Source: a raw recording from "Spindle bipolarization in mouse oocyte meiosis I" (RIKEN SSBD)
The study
Mouse oocytes build a spindle without centrosomes. The authors film live oocytes to test what kinetochores, their Ndc80 complex and the microtubule crosslinker Prc1 do in spindle bipolarization, and compare meiosis I with meiosis II.

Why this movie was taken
An Ndc80f/f Zp3-Cre oocyte in metaphase II was fused with an Ndc80f/f Zp3-Cre oocyte at the GV stage (meiosis I), to compare spindle formation at the two stages in a fused pair. Zp3-Cre deletes Ndc80 in the oocyte. It appears to be one recording of a set, alongside control, deleted and Ndc80-rescued oocytes. Left: confocal fluorescence, maximum projection of 12 planes 6 µm apart; green is probably EGFP-Map4 (microtubules), magenta probably H2B-mCherry (chromosomes). Right: transmitted light, middle plane only. Field 213 µm; 150 frames about 5 min apart, 0 to 745.7 min. The fusion time, the stage at the first frame and which cell is which are not labelled. Contrast is fixed and bleaching uncorrected; 33 frames are missing (black), and whole-field jumps are probably re-centring. Depth is lost in the projection.

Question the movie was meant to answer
In the fused pair, how are microtubules and chromosomes arranged over time in each cell, and what shape does any spindle take?

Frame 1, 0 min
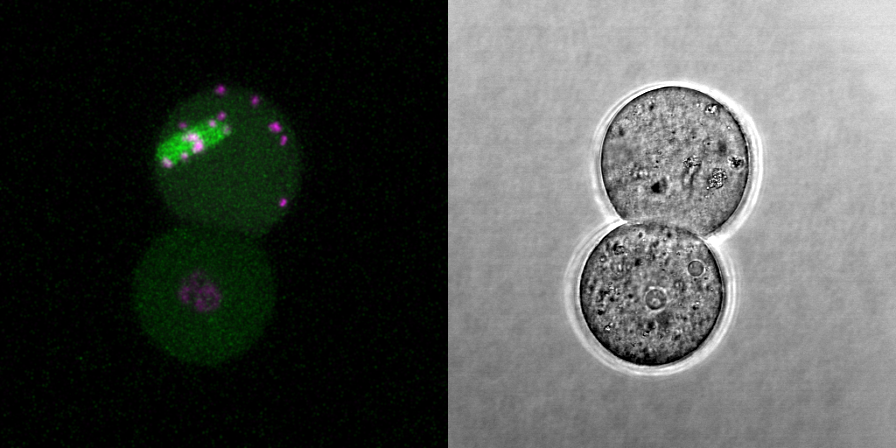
Two mouse oocytes sit pressed together, probably already being fused, with a dividing boundary still visible between them. Oocytes lack centrosomes, so microtubules nucleated around chromosomes must be sorted into two poles by motors and crosslinkers. In meiosis I, kinetochores help through Ndc80, which binds microtubules and, according to the study's premise, may also work with Prc1. Both cells come from the Ndc80-deleting background, so the pair asks whether spindles at the two stages differ in their need for Ndc80 when they share cytoplasm.

The upper oocyte is evidently the metaphase II partner. Its Map4-labelled microtubules already form a dense, elongated spindle, roughly 38 µm long, reaching the cortex, but its chromosomes form no tight metaphase plate. Some are strewn along the spindle and several lie far from it near the cell edge, as expected if kinetochores cannot hold microtubules.

The lower oocyte is still in prophase I arrest: H2B marks one dim, central nucleus with decondensed chromatin, transmitted light shows a round body there, probably the nucleolus, and Map4 is diffuse with no spindle. If the cytoplasms mix, high CDK1 activity from the metaphase II cell should push this nucleus into breakdown, but that has not happened yet.

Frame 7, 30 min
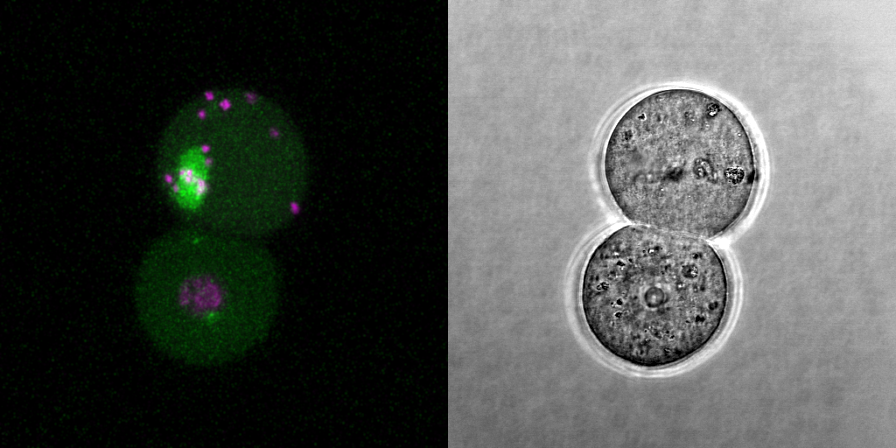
The two oocytes are probably already sharing cytoplasm, although a boundary line still lies between them. Diffuse Map4 in the GV oocyte climbs from about 70% to 90% of its partner's level, because the two cells change in opposite directions. The GV nucleus meanwhile gains over half again its starting H2B as the partner's cytoplasmic H2B falls by about 13%, as expected if free histone crosses and is imported. Unfused GV oocytes of the same study show little such nuclear gain before breakdown.

The GV oocyte begins to respond: a Map4 focus appears beside the nucleus from about 15–20 min, followed by a weaker one near the cell boundary. These are probably acentriolar microtubule-organizing centres, perhaps stirred by CDK1 activity arriving from the partner. Its nucleolus and confined H2B show no breakdown yet.

The metaphase II spindle is remodelling rather than breaking down. As it swings by roughly 60° along the cortex toward its partner, it becomes shorter and broader, from about 40 to 31 µm. Tilting could explain some of the shortening, but not readily the widening. Most spindle-associated chromosomes now cluster near its middle, although the strays are not recaptured. Some cortical strays and cytoplasmic granules drift in the same sense as the spindle, so bulk cytoplasmic movement probably contributes.

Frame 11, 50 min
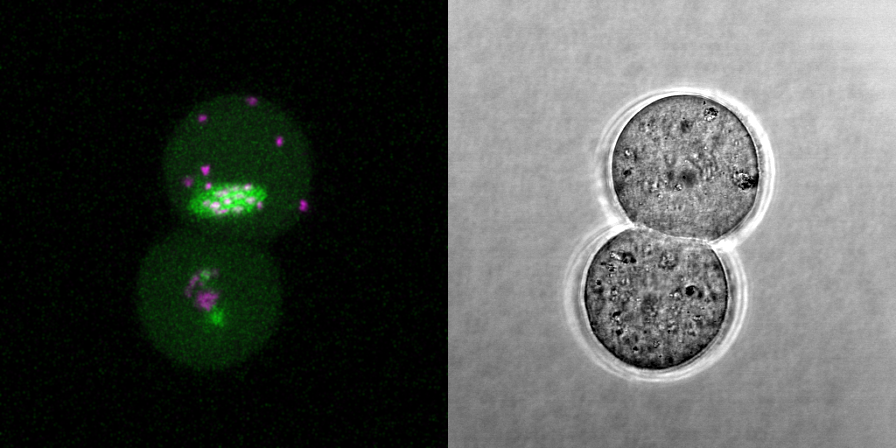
The GV oocyte enters meiosis I: its nuclear envelope opens between about 40 and 45 min. In that step its nuclear H2B signal, which had doubled since the start, drops by roughly 30% while H2B in its cytoplasm jumps by about 60%, as unbound histone spills out. The chromatin condenses from about 40 min, first into a clump and a curved strand, then more tightly, and the nucleolus fades at 45 min and is lost by 50 min. CDK1 activity from its partner probably drives this, since Map4 and H2B levels in the two cytoplasms are converging, but spontaneous resumption remains possible. The weaker Map4 focus has probably moved to the nucleus, leaving two foci on opposite sides of the chromatin but no spindle.

The metaphase II spindle swings roughly 100° further, ending parallel to the boundary. It regains about 37 µm with little change in width, and its chromosomes spread along it again. Tilt therefore probably explains more of the earlier shortening and mid-spindle clustering than I allowed. Between 40 and 45 min two strays seem to travel some 20 µm along the cortex toward the spindle. The spindle turns in the same sense, so cytoplasmic flow could carry them, although microtubule capture remains possible.

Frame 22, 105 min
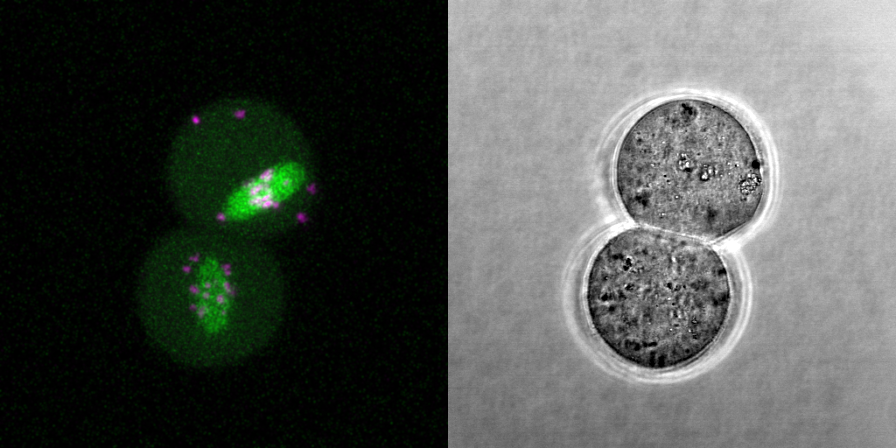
The GV-stage oocyte is now building its meiosis I spindle. By about 65–75 min its two opposed Map4 foci have been replaced by one continuous microtubule mass, which extends from about 30 to 36 µm between 80 and 105 min. The original foci may have given this array its axis, with motors then sliding microtubules outward, but its dim, blunt ends do not yet show a stable bipolar spindle. The condensed chromosomes have dispersed around and along it, some just outside the Map4 signal. That fits kinetochores without Ndc80, although early prometaphase could look similar. Its cytoplasmic H2B climbs further, from about two thirds to over four fifths of its partner's, well after envelope breakdown, so exchange between the cells probably continues although the boundary remains visible.

The metaphase II spindle elongates to about 46 µm and moves along the boundary to the cortex beside it. Most of its chromosomes gather mid-spindle, but at least one lies near each end. Because the spindle lengthens, tilt cannot readily explain this clustering, so Ndc80-independent alignment regains support. Separating chromosome sets are not seen, so nothing indicates anaphase. Several strays beside the spindle are no longer distinct by 80 min, having perhaps been captured or hidden in projection; cortical strays persist.

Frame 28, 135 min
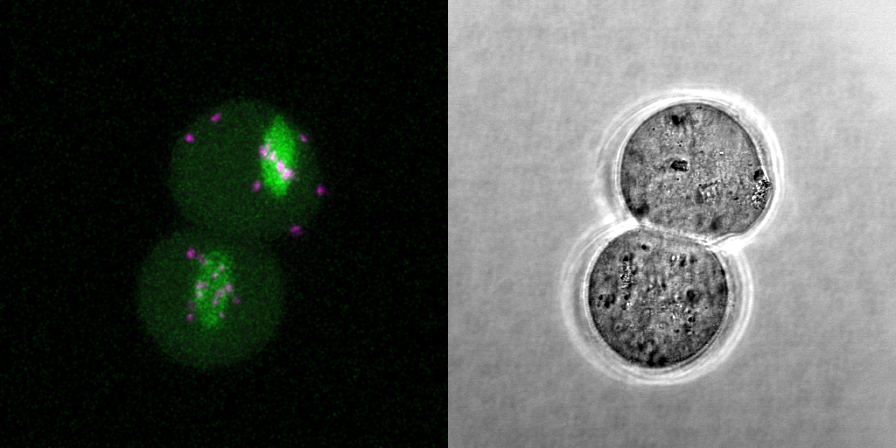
The metaphase II oocyte's spindle is now aligning most of its chromosomes without Ndc80. Its broad mid-spindle cluster resolves by about 125 min into a narrow, plate-like band that persists to 135 min, strengthening the case for arm-based forces or crosslinked microtubules that can gather chromosomes. The spindle swings roughly 55° further in the same sense as before, shortens to about 38 µm and keeps tapered ends. In projection it has now travelled some 240° around its cell since the start, so it is being carried round persistently, probably by cortical or cytoplasmic flow, rather than rocking in place. The band turns less than the spindle and ends oblique to its axis, so alignment looks imperfect, though tilt could contribute. One chromosome left near the pole now lies beside the spindle, while another emerges on its cortical side, either lost or merely uncovered by the rotation. Cortical strays persist.

The meiosis I spindle has stopped lengthening, holding near 37–38 µm with blunt, unfocused ends. Its chromosomes shift position but remain scattered along its flanks, with a few outside near the partner, and form no plate. Compared with its neighbour, this suggests weaker chromosome gathering without Ndc80, but it is also a much younger spindle.

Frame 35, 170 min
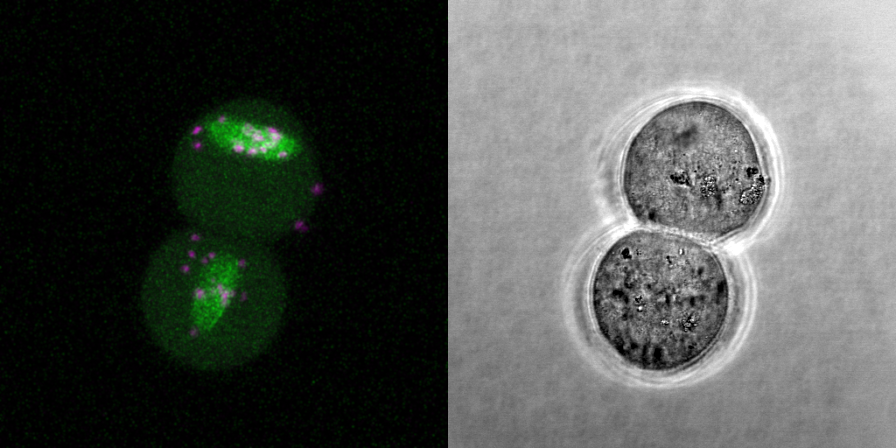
The metaphase II oocyte loses the plate-like band it had at 135 min. Its spindle swings some 75° along the cortex to the side away from its partner and lengthens to about 46 µm. From 145 min its chromosomes spread over roughly 20 µm, mostly toward one pole. Less tilt would not widen a true plate, but rolling could show an oblique sheet more face-on, so I overstated the earlier alignment. Two strays near the spindle come to overlap it, perhaps captured. Two far cortical strays move in the same sense as the spindle, again suggesting flow, while two others barely move and may be cortex-bound or polar body chromatin.

The meiosis I spindle stays near 40 µm, but its end away from the partner tapers. Its chromosomes separate into a mid-spindle group and five or six beyond the blunt, partner-facing end. Some gathering is therefore possible here too, while microtubules probably push unattached chromosomes outward at that end.

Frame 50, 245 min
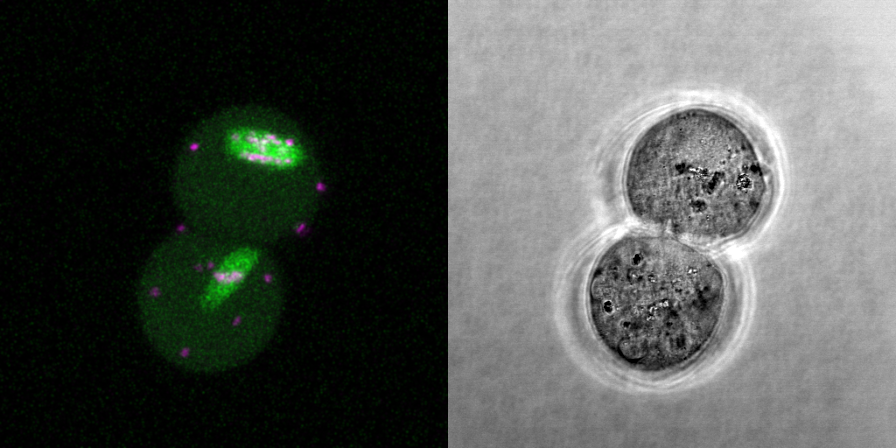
The meiosis I oocyte is now sorting its microtubules into a narrow, roughly bipolar spindle. Its Map4 array slims from about 16 to 12 µm while staying near 35 µm long, as expected if motors and crosslinkers bundle antiparallel microtubules. Its mid-spindle chromosomes tighten into a band by about 195 min, which persists but ends oblique to the spindle axis. My 135 min suggestion of weaker gathering here no longer holds. Other work finds that Ndc80 is needed for meiosis I bipolarization and recruits Prc1 to kinetochores (PMC12214816), and two unfused Ndc80-deleted oocytes of this study still have irregular, many-armed arrays at a comparable time. The metaphase II partner probably helps, since cytoplasmic Map4 and H2B are now nearly equal in the two cells, but one pair cannot prove it. Six or seven chromosomes remain outside, several having moved outward to the cortex or cell junction, so arm-based forces may centre some chromosomes while the unattached ones are pushed away or carried by flow.

The metaphase II spindle holds bipolarity without a plate. Its chromosomes spread almost to both ends, many along its margins, until about 230 min. It then shortens from roughly 45 to 37 µm, perhaps partly by tilting, and looks blunter. One nearby stray has joined or become hidden by it. No anaphase separation appears.

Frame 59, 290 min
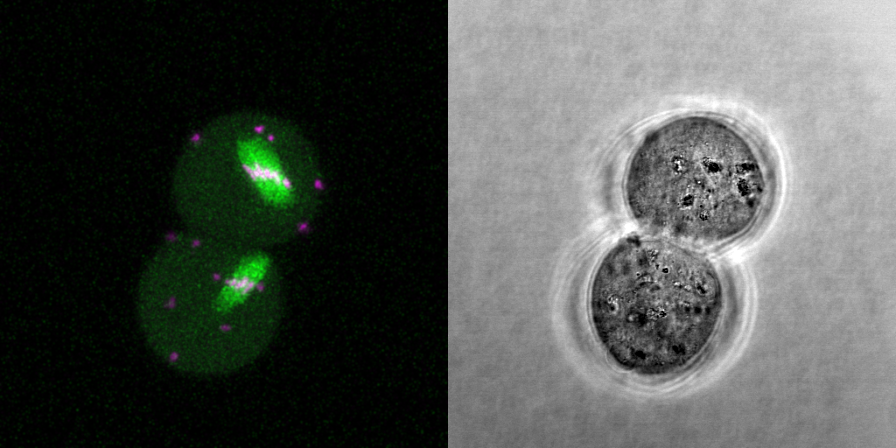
The metaphase II oocyte gathers its chromosomes into a mid-spindle band again. Its spindle swings about 40° toward the partner, in the opposite sense to its travel over the first three hours, while staying near 35–39 µm long. Whatever flow or cortical pull carried it round has therefore weakened or reversed. The chromosomes, spread along both margins at 245 min, form a broad central cluster by 270 min and a narrow band by 290 min. Because this band lies very oblique to the axis, like the one at 135 min, an oblique sheet that rolls between face-on and edge-on could explain both; my "without a plate" at 245 min was therefore too firm. Real regathering by Ndc80-independent forces remains possible. Two chromosomes appear beyond the cortical pole from 260 min and stay there, either lost or uncovered by rotation.

The meiosis I spindle holds its narrow bipolar form and oblique band, suggesting a steady state. One outlying chromosome drifts about 12 µm from its flank toward the boundary, while another on the opposite side closes to the spindle edge, perhaps captured. Uniform flow alone would not explain both. Neither spindle shows anaphase separation.

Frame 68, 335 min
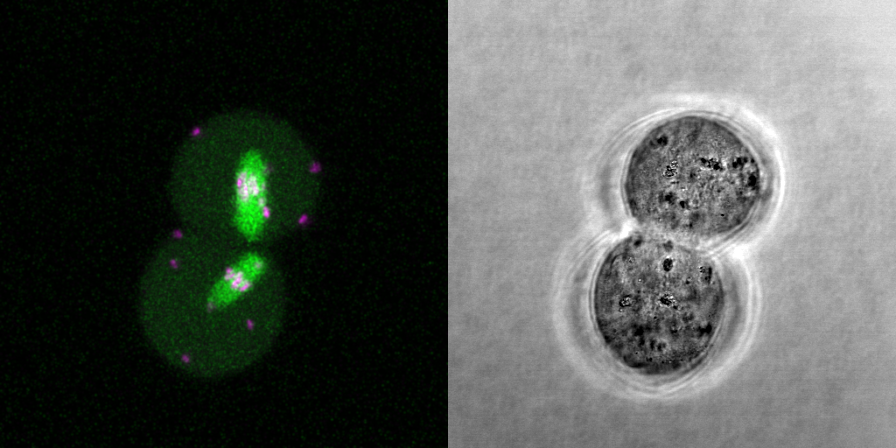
The metaphase II oocyte's spindle moves away from the cortex toward the cell interior while staying bipolar. In projection its midpoint lies about 16 µm from the cell centre at 245 min, 10 µm at 290 min and only 5–6 µm by 315–335 min. Metaphase II spindles are normally held beside an actin-rich cortex, so this anchoring is probably loose here. The spindle swings about 35° and lengthens from roughly 39 to 43 µm, bringing one pole to the partner boundary. From about 310 min its narrow chromosome band opens into a broad cluster nearer the other pole, with chromosomes trailing along one flank. This gradual opening during rotation strengthens the rolling-sheet reading, although real dispersal without Ndc80 remains possible. The two chromosomes beyond the cortical pole approach the spindle; one is left faintly at its flank, the other captured or hidden.

The meiosis I spindle stays narrow, near 36–38 µm, and its band becomes a compact mid-spindle cluster. Two flanking chromosomes join or overlap it by 300 min. A more distant stray approaches steadily and probably reaches the outer pole by 335 min. Other deep strays drift the same way, while one near the boundary moves oppositely, so cytoplasmic circulation could carry them; at 290 min I considered only uniform flow. The boundary persists, without anaphase.

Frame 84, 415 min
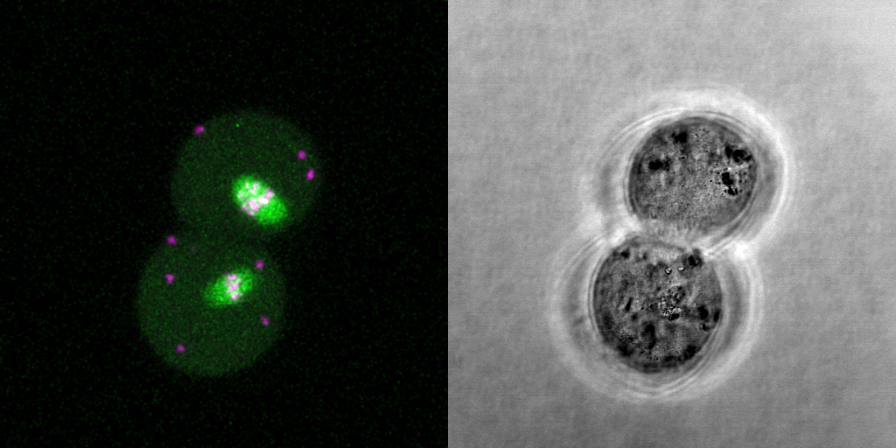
Both spindles shorten while remaining single, elongated arrays, so either their force balance is changing or they are tilting. The metaphase II spindle swings about 55°, its partner-facing pole moving along the boundary, and shortens from roughly 43 to 33 µm while broadening slightly. Its chromosomes concentrate toward the inner pole and form a rounded, partly ring-like cluster by 415 min. Tilt would show an oblique sheet more face-on, but does not easily explain the off-centre position, so uneven positioning without Ndc80 is likely. Two cortical strays move in the same sense, one by about 20 µm, while another barely moves, again suggesting flow with some cortical anchoring.

The meiosis I spindle shortens steadily from about 36 to 28 µm, so "steady state" at 290 min was too strong. It keeps a mid-spindle band, now more transverse. The chromosome at its outer pole lies just outside at 375 min, then is lost from view, so arrival there was not stable attachment. Another leaves or is uncovered at the partner-facing end. The boundary persists, and no anaphase separation appears.

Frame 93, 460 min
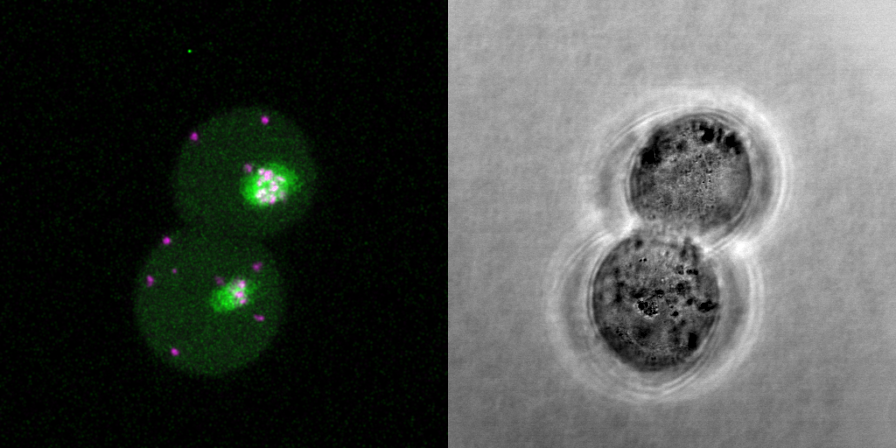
The metaphase II spindle has probably tipped toward the viewing axis and is starting to tip back, rather than collapsing. Its projected length falls from 33 to about 22 µm by 440 min while its width stays near 19–20 µm, then recovers to about 28 µm as its axis turns roughly 60°. When the spindle is roundest, its chromosomes form a broad, partly ring-like disc centred on the microtubules. That supports an oblique chromosome sheet seen nearly face-on and weakens my 415 min case for off-centre positioning. One chromosome appears at its flank by 460 min, either lost or uncovered. A cortical stray travels about 20 µm, with granules and the spindle turning in the same sense, favouring cytoplasmic rotation; another disappears by 430 min.

The meiosis I spindle remains bipolar at roughly 25–31 µm, so its shortening has not continued steadily. Its chromosomes loosen and sit nearer the partner-facing end, with one now at the opposite flank. The boundary persists, and neither spindle shows anaphase.

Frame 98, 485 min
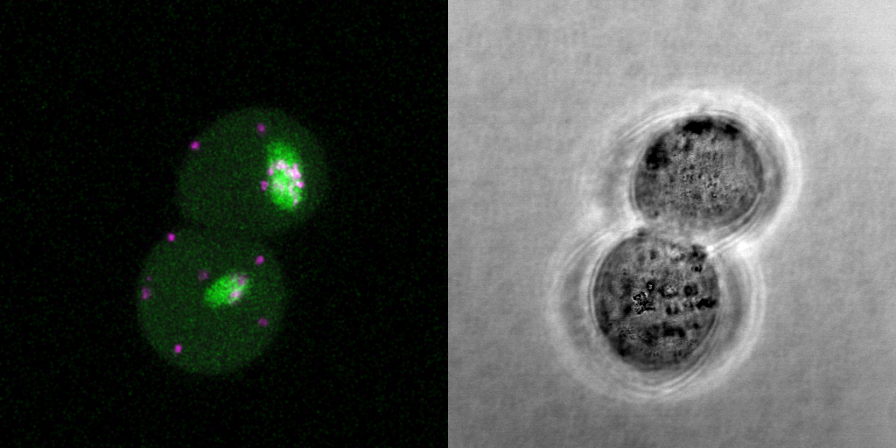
The metaphase II spindle stays bipolar and is probably turning back toward the focal plane. It becomes nearly round again at about 22 µm by 470 min, so my 460 min "starting to tip back" was premature. It then reaches roughly 34 µm by 485 min, its projected axis now some 80° from before. A spindle seen nearly end-on can change projected direction this much by tipping only slightly, so this need not mean a large rotation. Two cortical strays shifting only about 4 µm fit that reading, with little movement of the surrounding cytoplasm. Without Ndc80, its chromosomes sit around the microtubules rather than in a transverse plate: the disc opens into a ring, then into rows about 20 µm long on both flanks. A strongly oblique ring or peripheral shell explains this better than a flat disc. The flank chromosome turns with the spindle but remains loose.

The meiosis I spindle holds near 25 µm, its chromosomes still near the partner-facing end. The chromosome on its opposite flank drifts just clear of the microtubules, suggesting weak attachment. A faint stray moves about 12 µm outward. Neither spindle shows anaphase.

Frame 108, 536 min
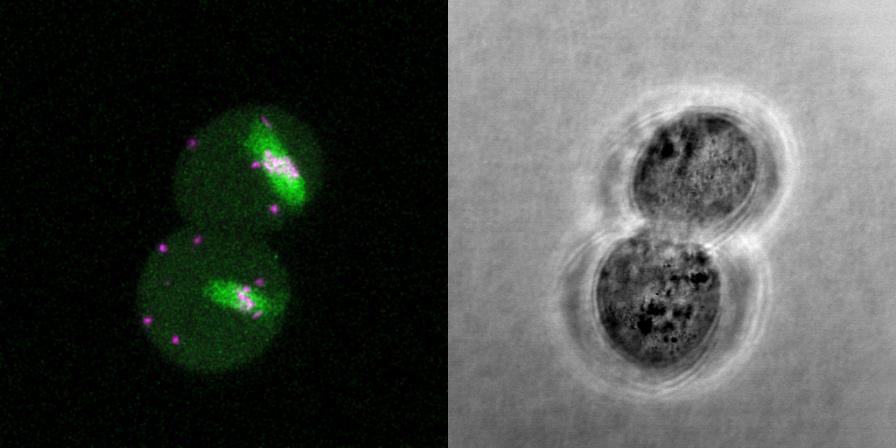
The metaphase II oocyte's spindle keeps its bipolar form and has probably returned close to the focal plane. It lengthens from about 34 to 46 µm, slimming slightly, and matches earlier maxima, so the round phases were probably end-on views. Its flank rows become an oblique mid-spindle band by 510 min, which favours a tilted, rolling sheet over the peripheral shell I preferred at 485 min. Containment is still imperfect without Ndc80: a chromosome appears beyond the cortical pole, expelled or uncovered, while the loose flank one slides about 12 µm to the inner pole. A cortical stray travels some 17 µm to the spindle's flank, perhaps captured.

The meiosis I spindle turns roughly 40° and extends from about 25 to 34 µm. Dim microtubules now project beyond its off-centre chromosome band, so tilt probably hid part of that half. The chromosome released at its flank drifts about 17 µm to the boundary, while two on the opposite side come to border the spindle. These opposed movements argue against whole-cell rotation. Neither spindle shows anaphase.

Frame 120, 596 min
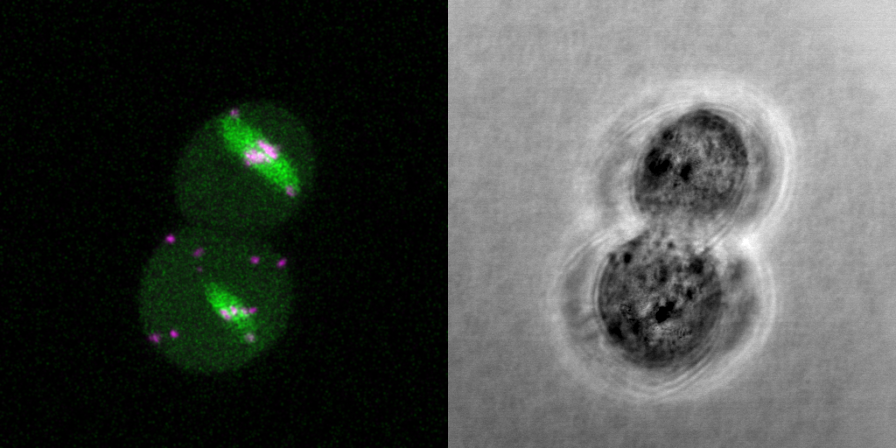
The metaphase II oocyte holds a long bipolar spindle with a mid-spindle chromosome cluster, so its microtubule crosslinks probably keep poleward and outward forces balanced without Ndc80. The spindle stays near 44–47 µm and swings about 20°. The loose chromosome near its inner pole meets the pole by about 556 min and turns with it, as does the one beyond the cortical pole. These two are probably tethered, perhaps by lateral microtubule contacts, so "expelled" at 536 min was too strong. The flank chromosome merges with the cluster, and a cortical stray fades from view.

The meiosis I spindle first extends to about 39 µm, splaying against the cortex by 556 min around a compact, near-central band. This confirms that tilt hid one half. It then turns roughly 25°, looks 31–35 µm long, and its chromosomes loosen toward the outer half, one appearing at that pole. A flank chromosome drifts some 11 µm toward the partner, again indicating weak attachment. Neither spindle shows anaphase.

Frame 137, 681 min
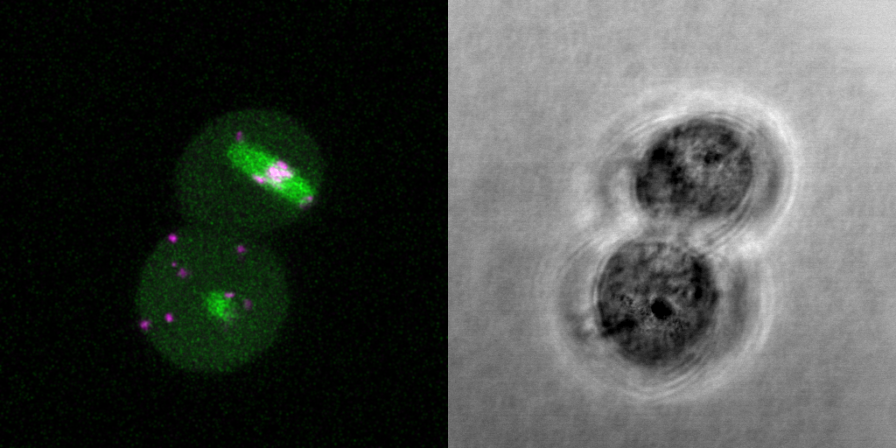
The meiosis I spindle has probably tipped steeply toward the viewing axis, though real loss of spindle length cannot be excluded. Its projected length falls from about 35 to 22 µm by 641 min, then more slowly to a nearly round patch about 17 µm across. Most of its chromosomes fade while the partner's stay bright, so bleaching alone cannot explain this; they probably sit too deep to image well. Bipolarity therefore cannot be judged here. One chromosome remains at its edge and another at its flank, perhaps the one that was at its outer pole. A partner-side stray drifts about 12 µm inward while two opposite strays move 7–8 µm toward the partner, consistent with circulating cytoplasm.

The metaphase II spindle stays bipolar, near 46–48 µm, and swings about 10°. Its chromosome cluster loosens around 641 min and compacts again by 666 min, still without a clean plate. Its two polar chromosomes stay with their poles, strengthening the case for tethering, although the cortical one ends slightly detached. It shows no anaphase separation.

